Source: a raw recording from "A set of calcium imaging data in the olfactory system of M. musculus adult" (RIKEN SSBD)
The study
In vivo two-photon GCaMP imaging of the adult mouse olfactory system, from sensory neurons to mitral/tufted cells, comparing activity during nasal airflow and during odors at several dilutions.

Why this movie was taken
It is one of a series pairing guaiacol or acetophenone with periodic or continuous airflow. This trial is labelled acetophenone 1:100 with periodic airflow, one artificial sniff per 0.6 s; odor, dilution and airflow are inferred from labels. The tissue is olfactory bulb, thought to be mitral/tufted cell dendrites in glomeruli (inferred). The GCaMP variant is not recorded. Both panels show the same 509 x 24 µm strip. Top: gray fluorescence, fixed contrast, lightly smoothed. Bottom: dF/F against the mean of 47-52 s, blurred by 4 µm: black no change, red +30%, yellow +80%, white +150% or more, blue -25%, cyan -50%. Excerpt of 207 frames, 0.106 s apart, each the mean of 3 scans, from 47.0 to 68.8 s of a 76 s recording. Stimulus times are not recorded; onset near 54 s is inferred from other trials in the series. No motion or bleaching correction; brain movement can mimic signal.

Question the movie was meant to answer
Does fluorescence in this strip change during sniff-like airflow and around the inferred odor time, and if so where, when and in which direction?

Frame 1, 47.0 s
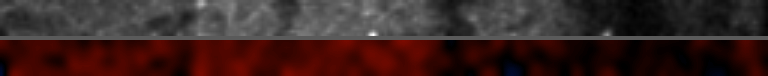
The strip cuts through the olfactory bulb's input layer, where sensory axons carrying the same odorant receptor converge on one glomerulus and release glutamate onto mitral and tufted cell dendritic tufts. Periglomerular and short-axon cells regulate that transfer, partly by inhibition. If the labelling is as inferred, GCaMP here reports calcium entering those tufts during synaptic drive and spiking. The mottled bright patches are probably glomerular neuropil, and the dim gaps between them borders, vessels or weakly labelled tissue.

Sensory neurons can respond to airflow as well as odor, because in other work they are sensitive to air pressure [PMC8007577], so each 0.6 s artificial sniff may itself drive the tufts. The trial asks how acetophenone alters that rhythm, and in which glomeruli.

No odor is expected yet. The tufts in the long stretch of neuropil on one side of the main dim gap already sit slightly above their own 47-52 s mean, by about 10%, while the labelled patch beyond the gap stays near its mean. Because the detector offset is left in, true fractional changes are probably somewhat larger. This could be an airflow-driven calcium peak shared by neighbouring glomeruli, spontaneous activity or a slow decline such as bleaching; a focus shift could also mimic it. One frame cannot separate these; a repeat every 0.6 s would favour airflow.

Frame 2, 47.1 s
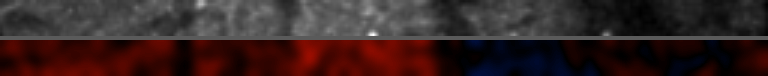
The glomerular tufts on the two sides of the main dim gap may be doing different things, but one 0.1 s step is too little to establish it. The tufts in the bright neuropil just before the gap hold their raised calcium, at about 13% above their mean, while those in the stretch next to them ease back to about 7% above. Beyond the gap, the labelled patch slips from just above its mean to about 2% below it.

If real, this split would suit separate glomeruli: each takes input from its own receptor type, so airflow could drive neighbours with different strength or phase, and periglomerular or short-axon inhibition could hold some down. However, patchy changes this quick and small are as likely to be noise or slight brain movement. The sustained rise before the gap is the firmer observation, and still not evidence of a sniff rhythm.

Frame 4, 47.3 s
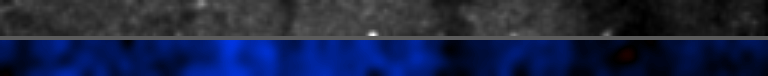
The tufts before the main dim gap lose their raised calcium within about 0.2 s, falling in the bright neuropil from roughly 13% above their mean to about 13% below it. The stretch bordering the narrower dim cleft falls furthest, to about 16% below. "Below the mean" need not signify inhibition: if the 47-52 s reference averages over sniff cycles, this is simply the trough between peaks, when receptor input pauses and the tufts clear calcium.

The patch beyond the gap, already lower, dips to about 10% below its mean and then recovers slightly while its neighbours are still falling. This tentatively suggests a different phase of airflow drive, as separate glomeruli could have.

A fall this quick is possible for a fast GCaMP variant if input stops abruptly, but axial brain movement could add to it. The bright specks stay in place, which argues against a large sideways shift only. The earlier "sustained rise" was in fact brief, and slow bleaching cannot explain its end. Recovery on a 0.6 s cycle would support airflow.

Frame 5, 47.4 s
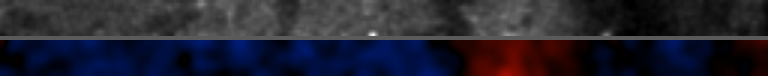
The tufts in the patch just beyond the main dim gap take up calcium in a single 0.1 s step, climbing from about 8% below their mean to roughly 9% above it. The tufts before the gap remain about 5-7% below theirs, though their trough is already shallower. The rise stops at the gap and fills most of the patch, as expected if one glomerulus receives a synchronous volley from its own sensory axons and its mitral and tufted cells respond together.

This strengthens the suggestion that the two sides follow airflow in different phases, the patch leading. Sensory axons with different mechanical sensitivity or latency could produce that offset, as could local inhibition delaying one side; the frames cannot distinguish them. Uniform axial movement fits poorly with so confined a rise, but uneven depth structure could still mimic it. Odor is not yet expected, so airflow or spontaneous input is likelier.

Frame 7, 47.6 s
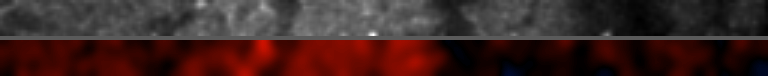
The tufts before the main dim gap refill with calcium over about 0.2 s, climbing in the bright neuropil from about 7% below their mean to about 16% above it, while the patch beyond the gap sinks back close to its own mean. This peak comes roughly 0.6 s after the one at 47.0-47.1 s, matching the artificial sniff period. It supports the idea that each puff of air drives these tufts through their sensory axons and that the earlier low was a trough between volleys. One repeat is not yet a rhythm.

The patch turned upward first and is already falling, so it leads by roughly 0.1-0.2 s, probably because its receptor input arrives sooner or is cut short by local inhibition. Before the gap, the stretch bordering the narrow cleft rises slightly ahead, but the bright neuropil catches up within one step.

Opposite changes argue against uniform focus drift, though tilting of the brain with breathing could mimic them.

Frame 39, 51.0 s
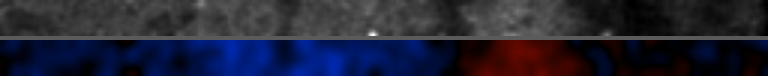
The tufts keep cycling with no clear change in peak height or resting level, so repeated input at the artificial sniff period now looks real and airflow drive likelier. Before the main gap, they swing from about 10-18% above to 10-17% below their mean. Troughs near 50.4 and 50.9-51.0 s fit a roughly 0.6 s cycle.

The patch keeps its lead. It is rising by 50.4 s, peaks at 50.5 s, and rises again now while the tufts before the gap are still low; the stretch beside the narrow cleft and the bright neuropil peak together at 50.6 s as the patch falls. A patch that stays ahead by about 0.15 s suggests a separate glomerulus whose receptor input, or local inhibition, sets its timing, whereas the tissues before the gap are too close in time to order.

The fall, within about 0.2-0.3 s, is as fast as in the first cycle. A bright speck at the strip edge dims in the troughs, less than the neuropil does, so sniff- or breathing-locked movement may still contribute. The unchanged pattern gives a pre-odor reference for the inferred odor onset.

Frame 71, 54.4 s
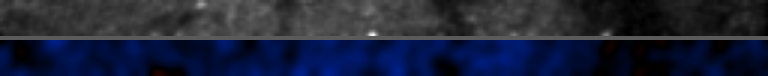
The tufts are still following the sniff rhythm, and no odor response has separated from it by the inferred onset near 54 s. Before the main gap, they empty to about 11-16% below their mean at 53.9-54.0 s, refill at 54.2 s to about 13% above it beside the narrow cleft but only 3-8% elsewhere, then fall again at 54.4 s, close to the 0.6 s cycle and within the earlier range.

The patch beyond the gap again turns upward first, at 54.0 s, though only to about 4% above its mean. The stretch beside the narrow cleft follows at 54.1 s, its rise ending near the cleft before the bright neuropil joins. That boundary suggests a separate glomerulus, though the two have mostly risen together until now. The weaker peaks may be ordinary cycle-to-cycle variation.

Acetophenone may not have reached the epithelium, or these receptors may respond poorly to it. The brightest edge speck changes less than the surrounding neuropil, which weakens, but does not exclude, the movement explanation.

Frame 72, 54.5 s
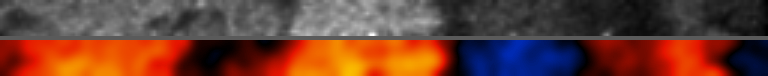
The tufts in the bright neuropil and in the stretch farthest from the main gap have probably begun their acetophenone response, taking up calcium in one 0.1 s step. The far stretch climbs from about 6% below its mean to about 45% above it, and the bright neuropil to just over 50%. Both overshoot every earlier peak, and they do so only 0.3 s after the last one, when the sniff cycle should be near its trough. Synchronous sensory input to these glomeruli would explain this. The tissue lying between them, next to the narrow cleft, barely joins in, at about 6% above its mean.

The patch just beyond the main gap moves the opposite way, to about 12% below its mean. Its receptors may not drive it while active neighbours recruit periglomerular or short-axon inhibition, but an airflow trough remains possible. Past it, faintly labelled tissue brightens by about 35-40%.

Opposite changes with borders near the glomerular edges, and edge specks that stay put, make movement less likely as the main cause. Persistence over later sniffs would strengthen the odor interpretation.

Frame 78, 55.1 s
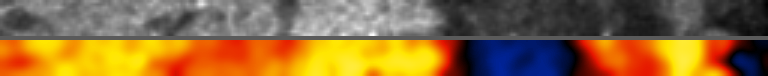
The acetophenone interpretation gains strength: the tufts before the main gap take up far more calcium than in any earlier sniff, then start a second rise one sniff period later. They reach roughly 120-140% above their mean by 54.7 s, drain to about 35-50% by 55.0 s, and in the bright neuropil climb again to about 80% at 55.1 s. Each puff probably delivers a fresh volley of odor-driven sensory input before calcium clears fully.

The tissue beside the narrow cleft joins strongly, reaching about 125%, but one step late; it lags again at 55.1 s, suggesting a separate glomerulus with later input.

The patch beyond the gap stays 11-15% below its mean for a whole cycle without its usual upturn to about 10% above, so an ordinary airflow trough no longer fits. Inhibition recruited by active neighbours is a plausible cause; reduced sensory input could look the same. In other work, suppressed mitral/tufted glomeruli are common and deepen as excitation elsewhere grows [PMC11908152]. Past it, the faint tissue reaches about 125% and drains less, so responses differ across glomeruli.

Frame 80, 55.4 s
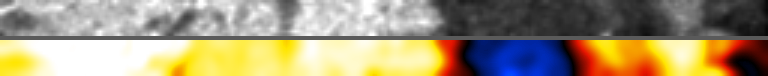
The odor-driven tufts complete a second large calcium peak, about 0.5-0.6 s after the first. This supports acetophenone riding on the sniff rhythm, with each puff bringing a new volley of sensory input. Most of the rise comes in one step: by 55.3 s the bright neuropil reaches about 140% above its mean, and the far stretch reaches nearly 150%, close to the top of the scale. The bright neuropil then begins to ease while the far stretch still climbs, so the two probably differ in input timing or calcium clearance.

In those two regions this peak is at least as high as the first. The tissue beside the narrow cleft follows later and reaches only about 105%, below its own first peak of about 125%, so its drive may already be adapting or meeting inhibition.

The patch beyond the gap dips again to about 15% below its mean as its neighbours peak. That fits lateral inhibition, though loss of its own airflow-driven input remains possible. The labelled tissue past it again rises, to about 125%.

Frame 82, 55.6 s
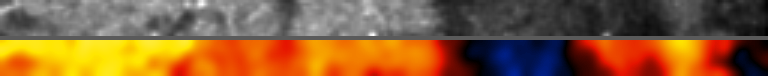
The odor-driven tufts enter the trough after their second acetophenone peak, probably because receptor input pauses between puffs and calcium clears. By 55.6 s the bright neuropil falls from about 100% at 55.5 s to 54% above its mean, and the tissue beside the narrow cleft to about 47%. The far stretch, which peaked latest, remains highest at about 77%. The whole decline fits a fast GCaMP emptying over 0.2-0.3 s, and the edge specks stay put, so movement is an unlikely main cause.

The patch beyond the gap holds near 13% below its mean through 55.5 s, then recovers to about 7% below in the same step that its neighbours drop. This is what weakening lateral inhibition would predict, but returning airflow input could do the same, since this patch also turned upward in its neighbours' troughs before odor. The labelled tissue past it declines to about 60%, still well above its mean.

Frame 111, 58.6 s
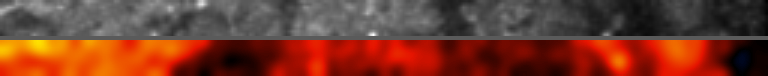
The tufts keep responding to acetophenone three to four seconds on, still locked to the sniff cycle, but glomeruli now differ in adaptation. At 58.2-58.4 s the bright neuropil again reaches about 125-130% above its mean and the far stretch more than 140%, almost as at onset, whereas the tissue beside the narrow cleft peaks near 80%, down from about 125% in its first sniff. Its trough has also fallen from about 40% to below 10%. Local adaptation or growing inhibition of that glomerulus would explain this; weaker odor delivery would have lowered its neighbours too. Elsewhere troughs are steady after the second sniff, about 25-35% in the bright neuropil and 40-50% in the far stretch, so fresh volleys carry the peaks.

The patch beyond the gap escapes its suppression step by step. It no longer stays low: it reaches about 11% above its mean in its neighbours' troughs and only about 6% below at their peaks, a swing as large as before odor but nearly opposite in phase to theirs. Weakening lateral inhibition or returning airflow input could explain this. Past it, a small spot stays about 40% raised even in troughs, perhaps a slower juxtaglomerular cell.

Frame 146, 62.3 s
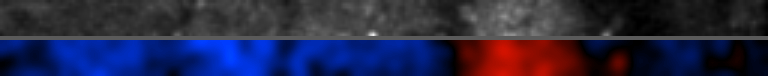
The acetophenone response stops after a last peak at 60.1 s, and the glomeruli pass into different after-states. The tufts before the main gap drain within about 0.7 s to below their pre-odor mean, and from about 61.0 to 61.7 s they lie almost flat, about 10-25% below it, with hardly any sniff peak. Air is evidently still pulsing, because the patch beyond the gap keeps a sniff-period cycle. The bright neuropil restarts first, rising from about 24% below its mean to 18% above it near 62.0 s, then falling to about 13% below. The far stretch and the cleft tissue make only weak upturns, to about 10% below.

Lost airflow drive after strong odor could reflect receptor adaptation, since mechanical and odor responses share a signalling pathway in other work, or lingering inhibition; the frames cannot separate these.

The patch reverses its odor-time suppression. It jumps to about 36% above its mean at 60.7 s, as its neighbours empty, then stays 10-27% above through later cycles. Release from lateral inhibition or rebound is plausible. Opposite shifts argue against bleaching alone. The spot past the patch decays smoothly from about 50% to 5%, as slow calcium clearance would produce.

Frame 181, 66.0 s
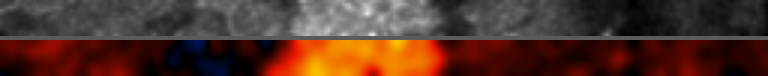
The glomeruli regain sniff-locked calcium cycles, unequally, and the bright neuropil overshoots. Its peaks jump to about 44% above its mean at 62.6 s and 58% by 63.2 s, then hold near 62-67% while its troughs return to about the mean, some four times its pre-odor peak. The far stretch recovers more slowly, from a peak at its mean to about 17-19% by 64.4-65.6 s, somewhat above its pre-odor 5-12%. The cleft tissue stays weak, reaching only about 5% above its mean and emptying to about 20% below. This graded recovery suits fading adaptation or lingering inhibition.

Traces of acetophenone could still feed the overshoot if this glomerulus is the most sensitive, although the far stretch responded as strongly to odor and rebounds far less. Local disinhibition or heightened sensitivity to airflow is also plausible. The sharp activity border suggests one glomerulus and argues against focus change as the main cause.

The patch beyond the gap loses its sustained elevation, its peaks falling to about 10-14% and its troughs to about its mean. It still falls as the bright neuropil peaks, but only shallowly, so activity in that neighbour alone probably does not explain its suppression during odor.

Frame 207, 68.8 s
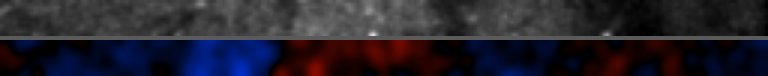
By the end of the excerpt the glomeruli are back on the airflow rhythm, with lasting differences, and the drop since 66.0 s reflects sniff phase rather than lost activity. The bright neuropil rises from just below its mean at 68.3 s to about 60% above it at 68.5-68.6 s, then drains to about 7% by 68.8 s. Its enlarged peak has therefore outlasted the last acetophenone peak by about 8 s, which favours a lasting gain in airflow sensitivity or reduced local inhibition, though traces of odor remain possible.

The gain is not confined to that glomerulus. The far stretch swings from about 11% below to 19% above its mean, peaking about twice as high as before odor, and the tissue past the patch also peaks higher, near 17%. The cleft tissue, which adapted during odor, has only recovered its earlier swing, from about -19% to +14%, and it now trails slightly, as it did during odor. Fading adaptation or inhibition, at different rates in each glomerulus, would explain this.

The patch beyond the gap turns up first and dips only about 5% as its neighbours peak, with a smaller cycle than before odor, so its sustained suppression belonged to the odor.

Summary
Glomeruli gather sensory axons of one receptor type onto mitral and tufted cell dendrites, and local interneurons adjust the transfer. If the labelling is as inferred, GCaMP reports calcium in those tufts. From 47.0 to 54.4 s the tufts cycled by about ±10-18% at the 0.60 s sniff period, with the patch beyond the main gap leading its neighbours by about 0.14 s. At 54.5 s acetophenone probably began to drive most glomeruli. Ten sniff-locked peaks followed, ending near 60.1 s. The bright neuropil and far stretch held 125-145% or more above the mean, whereas the cleft tissue adapted from about 125% to 70-75%. The patch stayed 11-15% below its mean for the first cycle, then escaped gradually. At odor end it rebounded to about 36% above, while the tufts before the gap emptied and lay nearly silent from 61.0 to 61.7 s. Airflow cycling then returned, enlarged to about 60-67% in the bright neuropil and about doubled in the far stretch, and stayed so to 68.8 s.

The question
Yes, fluorescence changes with both. Before odor, small cycles run 0.14 s apart on the two sides of the main gap (47.0-47.6, 50.4-51.0 s). The two matched trials with continuous airflow lack this cycle (about 1% or less in amplitude, against 15% here in the bright neuropil), so pulsed airflow, not the animal's own breathing, sets it. Sideways movement is negligible; puff-locked axial movement is not excluded, but the opposed phases make it an unlikely main cause. From 54.5 s, the bright neuropil, far stretch and tissue past the patch rise strongly, the cleft tissue joins slightly later, and the patch falls. A second acetophenone trial repeats this pattern closely. That acetophenone is responsible still rests on trial labels and inferred timing. Guaiacol at 1:1000 gives a similar pattern, so it is not specific to one odor, and a blank-air trial is needed.

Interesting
1. The patch's suppression begins with its neighbours' excitation, is sustained for about one cycle, weakens sniff by sniff and ends in a rebound. This could be lateral inhibition or reduced sensory input. Suppressed mitral/tufted glomeruli are common in other work [PMC11908152], although strong lateral inhibition comes from only a few surrounding glomeruli [PMC6367436]. The suppression is real, since it repeats across trials; its cause is uncertain. Imaging axon terminals and tufts together, then blocking GABA receptors locally, would separate these.

2. After odor, the tufts before the gap lose their airflow cycle for about a second while the patch keeps pulsing; then the bright neuropil's peak returns about four times larger and remains so 8 s later. Adaptation or inhibition could explain the pause; disinhibition, raised airflow sensitivity or trace odor the gain. Both effects recur in the second acetophenone trial, and the bright neuropil's enlarged cycle also follows guaiacol. With continuous airflow no cycling follows odor, so the enlarged rhythm needs pulsed air. Blank-air pulses, varied dilutions and longer recordings would test the cause.

3. The patch leads its neighbours within each sniff, by about 0.14 s before odor, 0.25 s during it and 0.15 s after. The cleft tissue has no reliable lag before odor but trails the bright neuropil by about 0.04 s during it and slightly less afterwards, so odor changes relative timing. Receptor-specific mechanosensitivity, nasal position or inhibition might set these offsets. I am sure of the patch's lead and less sure of the smaller lag, because frames are 0.1 s apart, though both repeat in the second trial. Faster imaging with recorded puff times and varied airflow would test it.

